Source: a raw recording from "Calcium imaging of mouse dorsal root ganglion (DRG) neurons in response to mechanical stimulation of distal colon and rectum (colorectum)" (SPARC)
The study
The authors image whole DRGs ex vivo, still connected to the colorectum, while stimulating it mechanically (distension, mucosal shear) and then chemically, to characterize the afferents and map where they lie in thoracolumbar and lumbosacral DRGs.

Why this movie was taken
It is one of many recordings, not chosen for what it shows and possibly uneventful. L5 DRG, male, 25.8 weeks, zymosan group (treatment not detailed). Stimulus, read from the file name: fluid flow along the colorectal lining (mucosal shear); onset times not recorded. VGLUT2 sensory neurons express GCaMP6f (brighter when calcium rises); only a small share serve the colon. Widefield. Top: fluorescence as deposited, reduced in size. Bottom: same field, aligned, each spot's rise over its baseline relative to its surroundings (black none, white 4%), lightly smoothed; it hides field-wide changes, and movement, focus shifts or debris can light it up. Rings or crescents there during tissue shifts are probably dust. 175 frames, 0 to 34.8 s, one in 12 kept, so brief events can be missed; the record's frame rate and pixel size do not fit this file. Scale unknown.

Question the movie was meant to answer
Do any neurons in this ganglion change calcium during mucosal shear, and if so which, where and when?

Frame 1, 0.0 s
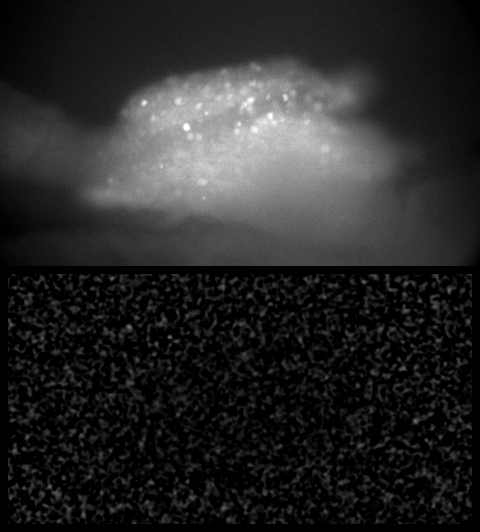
The L5 ganglion holds the cell bodies of sensory neurons, each with one axon that splits, sending one branch to the periphery and the other to the spinal cord. When fluid shear deforms the colorectal lining, mechanosensitive endings there can fire. Spikes travelling up the axon can invade the soma and open voltage-gated calcium channels, and GCaMP6f in the VGLUT2 neurons then brightens quickly and fades more slowly, typically over a fraction of a second to seconds. In mice, colorectal afferents are concentrated in ganglia around T13–L1 and L6–S1, so L5 probably contributes few, and any response may involve only one or a handful of cells. Zymosan can sensitise colorectal afferents in other work, but one ganglion cannot test that here.

At this moment the ganglion appears quiet: no soma stands out from the noise in the relative-change view. The scattered round bright somata, densest along the ganglion's upper flank, therefore probably differ in indicator expression, resting calcium or depth rather than in firing. Dimmer neurons blend into a haze from deeper, out-of-focus tissue, where weak responses would be hard to detect. Whether shear has begun is unknown, so this frame gives a reference rather than a confirmed pre-stimulus state.

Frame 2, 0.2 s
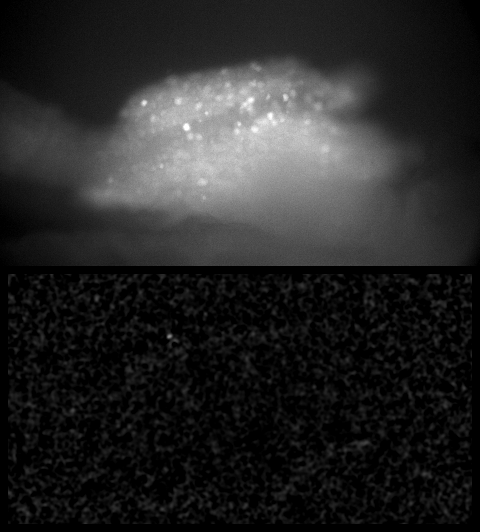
No neuron in the ganglion shows a convincing calcium rise over this 0.2 s, so the sensory somata still appear quiet. The bright cells along the upper flank keep their brightness and arrangement, which fits the earlier reading that they differ in indicator level, resting calcium or depth rather than in firing.

The one point that stands out in the relative-change view is smaller than most of the visible somata and lies at or just outside the ganglion's upper margin, with no matching cell in the fluorescence. It was already faintly present at 0.0 s, so debris or a slight tissue shift explains it better than a spiking afferent. A faint elongated streak over the hazy lower tissue is barely above the noise and does not have the round shape of a soma.

GCaMP6f can begin to brighten within this interval, but a weak response or a deep cell could still be missed, and shear may not have started.

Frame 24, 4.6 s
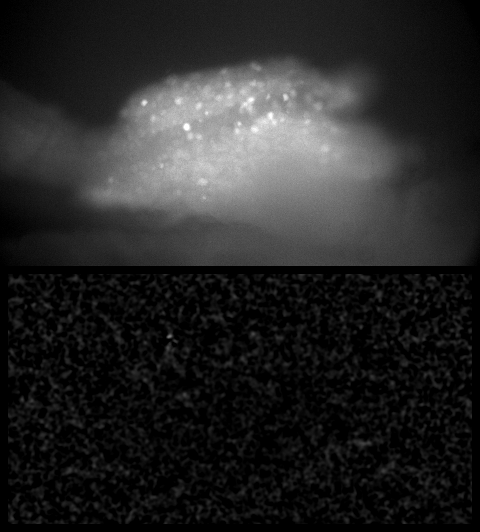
The ganglion stays quiet over these 4.4 s: no sensory soma shows a round, cell-sized calcium rise with a fast onset and decay. The brightest neuron drifts less than 1% above its baseline over about 3–4.6 s, too small and gradual to read as spikes. Sustained or repetitive firing is therefore unlikely in the well-focused cells, because closely spaced spikes would let GCaMP6f signal accumulate. In DRG somata a single spike usually lifts GCaMP6f by more than 3% and takes 1–2 s to recover [PMC6513768], so at samples 0.2 s apart even isolated spikes in focused cells should mostly show; weak responses in deep, blurred cells would be diluted by the haze.

The tiny point at the upper margin stays lit for most of this interval without a calcium-like rise and decay, which further supports tissue movement or debris at the edge rather than an afferent. The streak over the hazy lower tissue comes and goes, and is clearest at 4.2–4.6 s, when the upper margin also changes.

Either shear has not begun, or it does not strongly drive the visible L5 neurons; silence cannot separate the two.

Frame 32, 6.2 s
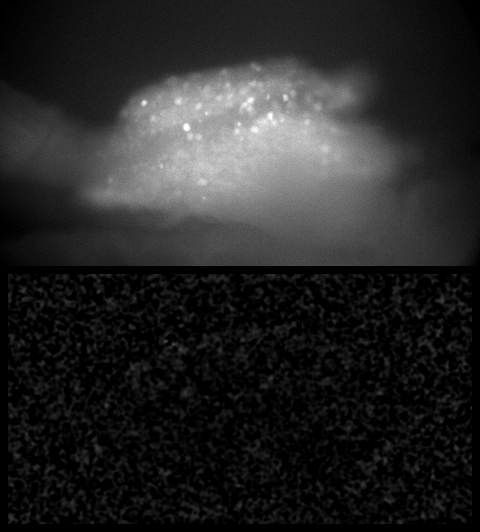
The sensory neurons remain quiet through 6.2 s: none of the distinct somata, including the bright ones along the upper flank, develops a round calcium rise above the noise. Any shear-evoked spiking in the well-focused cells is therefore still absent, too brief or too weak to register.

The faint streak over the blurred lower flank broadens slightly around 5.6 s and is gone by 6.0 s. GCaMP6f could fade that fast after a few spikes, so timing alone does not rule out a deep neuron. However, the patch is elongated, has no visible soma beneath it, and appears while the opposite upper margin also shows a faint band and the flickering point. Weak changes at two edges of the ganglion together fit a small movement or focus shift of the tissue better than afferent firing. Flow through the attached colorectum could tug on the ganglion, but nothing here shows that shear has started.

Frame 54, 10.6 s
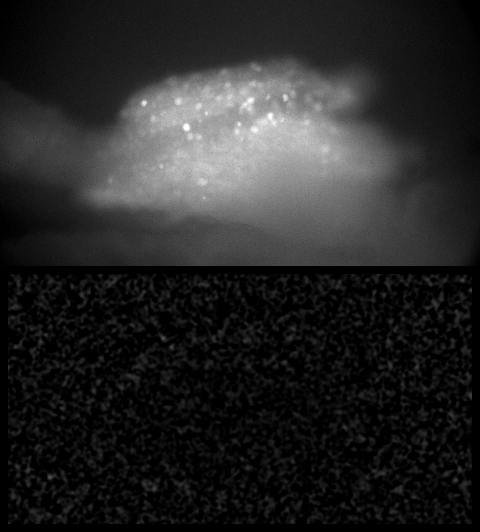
The sensory neurons stay quiet through 10.6 s: no soma, whether among the bright cells of the upper flank or the dimmer ones below, shows a cell-sized calcium rise that outlasts the flicker between frames.

The only patterned change is a very faint band that follows the ganglion's upper contour around 7.0–7.6 s and has largely gone by 9.2 s. Colorectal afferents are a sparse minority, so their firing should light up separate round somata rather than a continuous strip along the edge. A slight movement or focus shift of the tissue therefore explains the band better, in line with the edge changes noted before 6.2 s. The streak over the blurred lower flank does not clearly return, so nothing new supports a deep responding neuron there.

The longer silence argues further against sustained firing in well-focused cells, but it cannot show whether shear has started.

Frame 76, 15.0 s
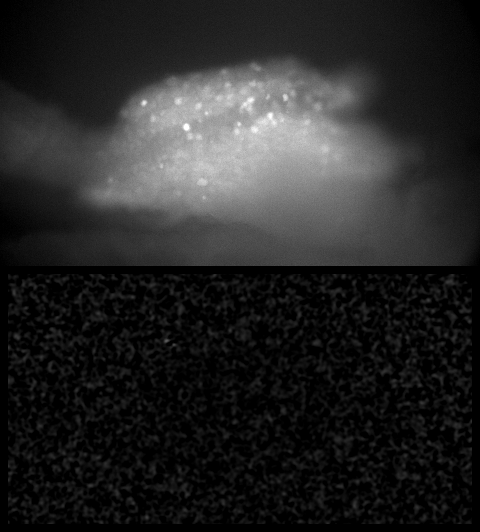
The distinct L5 somata remain quiet through 15.0 s: none develops a calcium rise that builds and then decays over successive frames, and the bright cells of the upper flank keep their relative brightness. One compact, cell-sized patch in the ganglion's lower tissue, on the side away from the blurred flank, is faintly raised at 12.4–12.6 s. It is close to the noise, so it would have to recur at the same place to count as a firing neuron.

The flecks at the ganglion's upper margin light up at 10.8 and 12.2 s, and again from 14.2 s to the end of the interval. Each is smaller than most of the somata, so a contrast edge shifting slightly with the tissue still explains them better than an afferent. A weak streak over the blurred lower flank at 14.0–14.6 s is gone by 15.0 s, again with no soma beneath it. A very faint rounded patch near the top margin at 14.8–15.0 s is barely above the noise.

If shear is already under way, it is not producing sustained firing in the well-focused neurons. Deep responders could still be missed.

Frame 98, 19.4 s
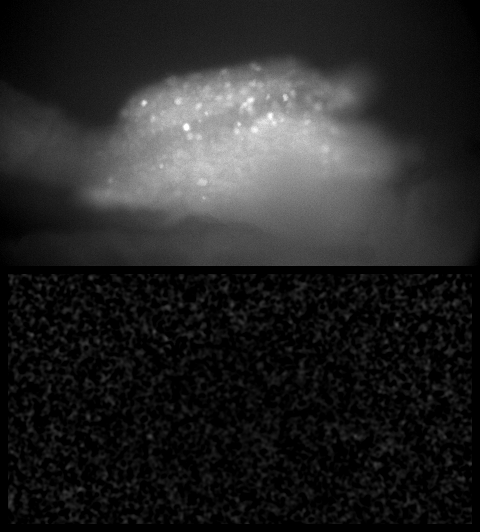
One L5 sensory neuron now shows a brief calcium transient. A round, cell-sized spot among the upper-flank cells rises by about 4–5% within one 0.2 s step at 16.6 s, then falls to about 2% at 16.8 s, 1% at 17.0 s and baseline by 17.2 s. It brightens and fades in place, on tissue with no bright soma, so the active cell is probably a dim or slightly deep one. That course fits one or a few spikes invading a soma: in DRG neurons a single spike usually lifts GCaMP6f by more than 3% [PMC6513768]. The same spot brightens in other recordings of this ganglion, during shear and during distension, so this cell is active but not clearly tuned to shear.

A second, weaker rise appears at 19.0–19.4 s in the lower tissue, where a faint patch was raised near 12.6 s. Its return to one place makes a second firing neuron plausible.

The streaks over the blurred lower flank return at 16.8–17.4 s and fade by 18.0 s, with the upper-margin flecks lit as well. This pairing at two distant edges fits brief tissue movement or a focus shift rather than a deep afferent. It follows the neuron's rise and does not mark shear onset.

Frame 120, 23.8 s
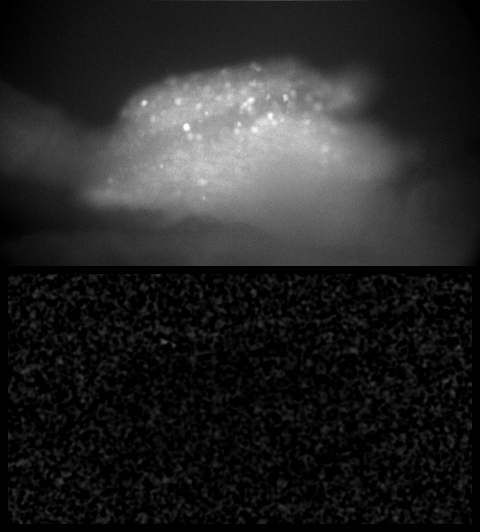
The L5 sensory neurons show no new calcium transient through 23.8 s: the weak rise in the lower tissue fades by about 20.2 s, and no soma among the bright upper-flank cells or the dimmer ones below shows a round rise of its own. Whatever drove the earlier spikes is not sustaining firing.

The clearest changes are again at contrast edges. The streaks over the blurred lower flank appear at about 20.0–20.4 s, are gone by 20.8 s, and return at 22.4–23.0 s before disappearing. The upper-margin flecks accompany both episodes, but are strongest at 21.8–22.2 s, when the flank shows no streak, so the pairing is loose.

The flank episodes near 14.2, 17.0, 20.2 and 22.8 s fall about 3 s apart, yet the flank was still from 6 to 12 s, so steady pumping does not explain them well. A deep afferent firing in bursts would not explain flecks at a distant edge or the changing streak shapes. Irregular tissue movement is more likely, perhaps from fluid flow or gut contraction, and it does not show when shear began.

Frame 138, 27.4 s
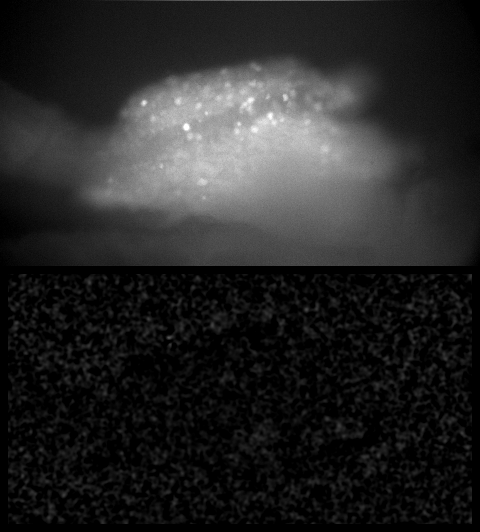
The L5 sensory neurons stay quiet through 27.4 s: no soma on the upper flank or below it shows a cell-sized calcium rise that builds and decays, and the bright cells keep their relative brightness.

The upper-margin flecks are strongest at 25.6–26.2 s, when the blurred lower flank shows no streaks. The flank changes afterwards: a short streak appears at 27.0 s, broadens into diffuse patches by 27.2 s and lies beside a darker band at 27.4 s, with another weak patch near the upper margin. A rise next to a fall is what a small displacement or focus change of blurred tissue would produce, whereas an active afferent should brighten as a round spot and fade in place.

No flank episode came near 26 s, so the spacing of about 3 s was not sustained, and the two edges change separately. Irregular tissue movement is the safer reading, and shear onset remains unknown.

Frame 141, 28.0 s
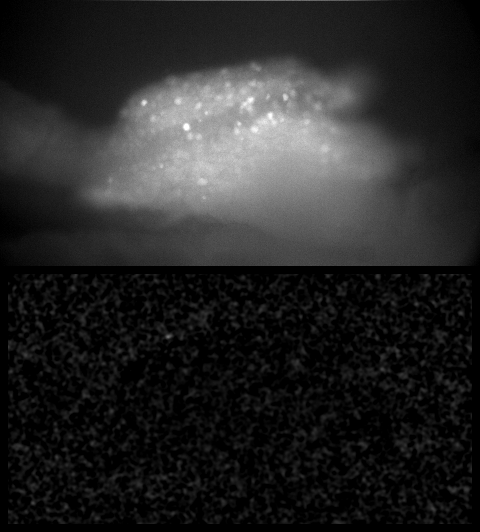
The L5 sensory neurons stay quiet from 27.4 to 28.0 s: no soma shows a round calcium rise, and the bright upper-flank cells keep their relative brightness. These samples are only 0.2 s apart, so a GCaMP6f transient in a well-focused cell lasting several tenths of a second should have spanned at least two of them.

The ganglion's edges change instead. The diffuse patches over the blurred lower flank are gone by 27.6 s, while the darker band beside them lingers and fades by 28.0 s. Meanwhile the upper-margin fleck strengthens, with a faint haze along that contour and a darker strip just inside it. Paired rise and fall along an edge fits tissue settling slightly or drifting in focus, and supports the earlier reading of the lower-flank patches as movement rather than firing. Whether flow is driving that movement remains unknown.

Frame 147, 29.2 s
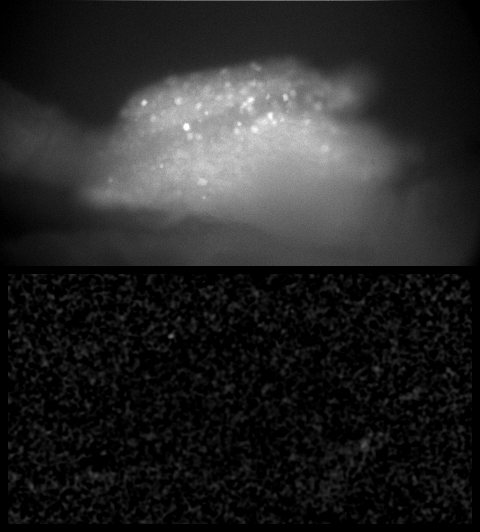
The well-focused L5 sensory neurons stay quiet through 29.2 s. Over seven samples 0.2 s apart, no soma on the upper flank shows a round calcium rise, which makes a multi-spike transient there unlikely, though a single spike could still stay under the noise.

The blurred lower flank changes instead. It shows nothing until 28.8 s, then a diffuse patch appears at 29.0 s and strengthens by 29.2 s. A GCaMP6f rise in a deep neuron could begin at this pace, and scattered light would blur it. However, the patch is elongated, with no soma visible beneath it, and a fainter, roughly parallel streak joins it farther up the flank. Slight bending or a focus shift of the tissue probably explains both better than afferent firing. The upper-margin fleck persists throughout without a matching jump, so any movement seems local. A smooth decay confined to one round spot would favour a neuron.

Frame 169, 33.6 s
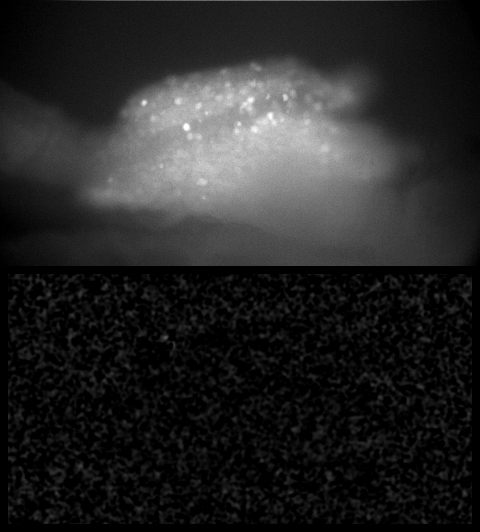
A probable sensory neuron in the ganglion's lower tissue, on the side away from the blurred flank, now shows two calcium rises at one place. The spot brightens abruptly by about 2% at 30.8 s and fades by 31.4–31.6 s, then rises again at 32.4 s to about 3%, stays up until 32.8 s and decays by about 33.6 s. It is round and cell-sized, lies beside a dim soma, and occupies the place that rose weakly near 12.6 and 19.2 s. Repeated fast rises with slower decays in place fit a few spikes at a time, with the longer second event suggesting a short burst. The second rise overlaps a lower-flank episode, but the first comes with little change there and neither with a shift of the whole field, so movement alone is a poor explanation. The same spot is also active in other recordings of this ganglion, including one during distension, so firing need not mean a response to shear.

The blurred flank behaves differently. Its patch was gone by 30.0 s, faint at 30.6 s, replaced by a darker area at 31.4 s, then back as an elongated streak at 32.0–33.0 s. This swing, with a faint band along the upper contour at 31.4 s, still favours tissue or focus shifts there. Shear onset remains unknown.

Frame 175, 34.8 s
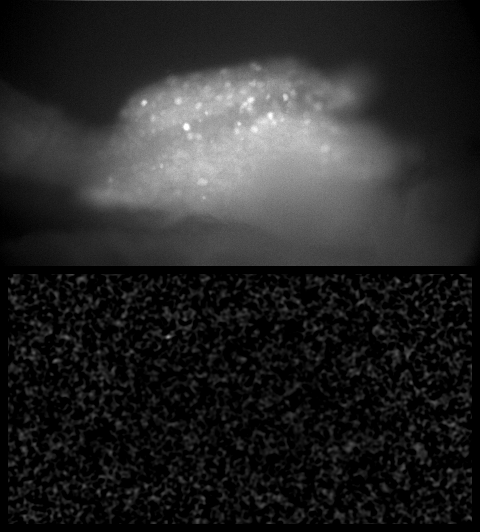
The L5 sensory neurons end the recording quietly: from 33.8 to 34.8 s no upper-flank soma shows a round rise, and the lower-tissue spot that brightened at 30.8 and 32.4–33.4 s does not fire again.

The blurred lower flank goes through one fuller episode: a diffuse patch appears at 33.8 s, gains a second limb by 34.0–34.2 s, narrows into a streak at 34.4 s, weakens, and is no longer distinct at 34.8 s, although noise is higher across that last sample. About a second is a plausible length for a GCaMP6f transient, but a firing soma should rise quickly and fade in place. This signal builds gradually and changes shape with no visible cell beneath it, so bending or refocusing of deep tissue remains more likely. The lower-tissue spot stays silent through this strong flank episode, which argues that its own rises were not movement.

Over 34.8 s, then, one dim upper-flank neuron fired briefly at 16.6 s and a probable second neuron fired a few times in the lower tissue, while the rest gave no clear sign of activity. That sparseness fits L5 supplying few colorectal afferents, but with shear onset unknown these transients cannot be called shear responses.

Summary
The L5 ganglion houses sensory neuron somata whose peripheral axons mostly serve the hindlimb, with few reaching the colorectum. If shear excites a colorectal ending, spikes can invade its soma, open calcium channels and brighten GCaMP6f. From 0 to 34.8 s almost all distinct somata stayed quiet. One dim cell among the bright somata of the upper flank showed a transient of about 4–5% at 16.6 s that was gone by 17.2 s. A probable second neuron, in the lower tissue away from the blurred flank, rose near the noise at 12.6 s, weakly at 19.2 s, and more clearly at 30.8 s (about 2%) and 32.4–33.4 s (about 3%).

Other changes were at the ganglion's contrast edges. Small flecks flickered at the upper margin, and streaks came and went irregularly over the blurred lower flank, notably at 4.4, 17.0, 20.2, 22.4–23.0, 27.0, 29.0–29.2, 32.6–33.0 and 33.8–34.6 s. Their changing shapes, neighbouring dark areas and lack of a visible cell favour tissue movement or focus change over firing. Shear onset is unknown.

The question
Some calcium changes do occur: one neuron in the upper flank at 16.6 s, with good confidence, and a probable one in the lower tissue, mainly at 30.8–33.4 s. Whether shear caused them is not shown. Onset was not recorded, and both spots also brighten in other recordings of this ganglion, one of them during distension, so ongoing firing or broad mechanosensitivity would explain them equally well. In an earlier study of this kind, only 7 of 791 colorectal afferents lay in L5, and all seven responded only to noxious distension, not to shear [PMC6513768], which makes a shear-specific response here less likely. The movie argues against strong, sustained firing in the well-focused neurons; weak responses in deep cells could be missed.

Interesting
1. The two active cells are not among the brightest somata, so a bright resting cell is not a busy one. Resting GCaMP6f could reflect sensory subtype, indicator expression or resting calcium. The variation is certain, its cause is not. Subtype staining and a calcium-independent reference signal would separate these.

2. The two neurons fire sparsely across recordings with different stimuli. They could be ongoing firers: about 5% of mouse DRG neurons fluctuated without stimulation in vivo [PMC5898788]. Cut hindlimb axons, zymosan sensitisation or real colorectal input are alternatives. I am fairly sure of the transients, especially the upper-flank one, and unsure of the source. Repeated runs with logged shear onset, no-stimulus runs and a block of the colorectal nerve would test this.

3. The blurred lower flank changes repeatedly and irregularly, sometimes together with the upper margin. Colorectal contraction or flow might tug on the ganglion through its nerve, but bath drift or a deep neuron remains possible; confidence in movement is moderate, in its source low. Recording gut motion and flow alongside a calcium-insensitive marker, with contraction blocked, would test this.

